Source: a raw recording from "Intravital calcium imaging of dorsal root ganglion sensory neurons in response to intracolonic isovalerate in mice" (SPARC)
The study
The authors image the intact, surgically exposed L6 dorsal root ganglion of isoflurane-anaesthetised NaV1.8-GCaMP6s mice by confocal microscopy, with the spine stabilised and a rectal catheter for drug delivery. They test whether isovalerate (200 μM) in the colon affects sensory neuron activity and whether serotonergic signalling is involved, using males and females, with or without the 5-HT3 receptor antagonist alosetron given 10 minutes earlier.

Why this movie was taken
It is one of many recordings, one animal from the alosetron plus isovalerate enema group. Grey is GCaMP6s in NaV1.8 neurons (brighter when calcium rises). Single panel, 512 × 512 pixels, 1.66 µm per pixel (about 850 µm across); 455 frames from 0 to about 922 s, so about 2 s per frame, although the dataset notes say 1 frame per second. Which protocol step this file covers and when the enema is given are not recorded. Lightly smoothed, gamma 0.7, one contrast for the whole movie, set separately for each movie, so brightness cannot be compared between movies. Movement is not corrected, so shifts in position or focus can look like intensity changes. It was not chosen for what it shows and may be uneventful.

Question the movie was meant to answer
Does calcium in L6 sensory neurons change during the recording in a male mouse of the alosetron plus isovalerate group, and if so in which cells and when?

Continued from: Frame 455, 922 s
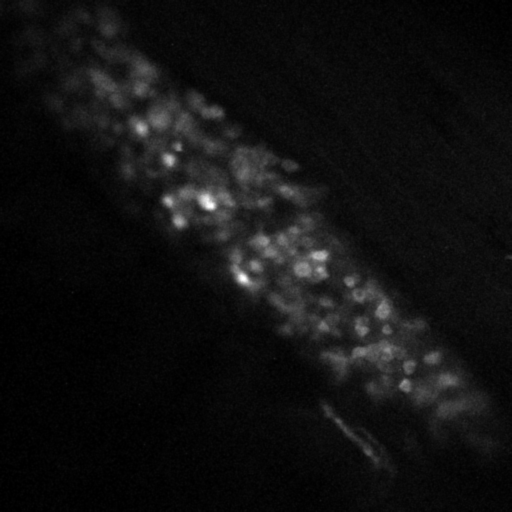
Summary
NaV1.8 neurons, mostly nociceptors, carry signals from peripheral tissues to the spinal cord. When spikes invade a soma, calcium enters and GCaMP6s brightens, then fades as calcium is pumped out and buffered. Throughout the movie most neurons stayed near baseline while a subset fired repeatedly, several with clock-like regularity from the first minutes to the end: a near-half soma every 35 s, a small soma bordering the mid-ganglion cluster every 45 s, a cluster cell about every 18 s, another in long bursts every 86 s, and a far-end soma about every 100 s. An edge neuron fired at 2 s, from 42 s and at 530 s, and another far-end neuron only once, at 820 s. Discharges overlapped most at 83–91 s, without lasting recruitment. A few cells changed slowly: two near-half somata rose from about 180 s and a small one near them from about 290 s, a soma across from them began bursting at 308 s, one touching the bright pair rose at 512 s and took minutes to decay, and a marginal soma more than doubled by the end. The pair stayed brightest but slowly dimmed, which favours high expression or chronically raised calcium.

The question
Partly answered. Calcium does change in scattered L6 neurons, mainly as repeated, independently timed discharges. The ganglion drifted by only about 5 µm in all and neighbours stayed steady, so movement does not explain the clear events. Discharges were about as frequent in each quarter of the recording, with no sustained, shared response. In other work 6.5% of lumbosacral neurons in males responded to intracolonic isovalerate, and alosetron reduced this [PMC13257258]. A handful of cells with a new onset here would be compatible with such a small response, but some cells also fell silent, including a mid-ganglion soma that fired almost continuously until about 120 s. With no enema time or colonic label, the movie cannot say whether isovalerate caused, or alosetron reduced, any firing.

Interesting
1. Regular firing is the main feature of this animal. Three other animals of the dataset (one alosetron, two isovalerate only) showed one such cell or none at the same detection settings, though contrast differs between movies. Different intervals in different cells argue against one common gut, bladder or breathing rhythm; intrinsic pacemaking, injury from exposure, or separate receptive endings could each explain it. High confidence in the rhythm, low in the cause. Test with local anaesthetic on the nerve, which silences activity arriving from the periphery [PMC11017743].

2. Slow rises gather in a few near-half cells between about 180 and 310 s, while the typical soma changes by about 1%. This is the best candidate for a delayed response, but thin processes beside the ganglion brighten over the same period, so slight focus drift may contribute. Low to moderate confidence. Test with marked enema times, z-stacks and vehicle controls.

3. Neighbouring neurons mostly fire independently: among 16 active cells, paired onsets coincided no more often than chance. Colonic inflammation increases gap-junction coupling of satellite glia and, in few cells, of neurons [PMC4602093], so coupling may be low here. Moderate confidence; the overlap at 83–91 s is the one possible exception, and its excess over chance depends on the event threshold. Test onset correlations before and after gap-junction blockers.

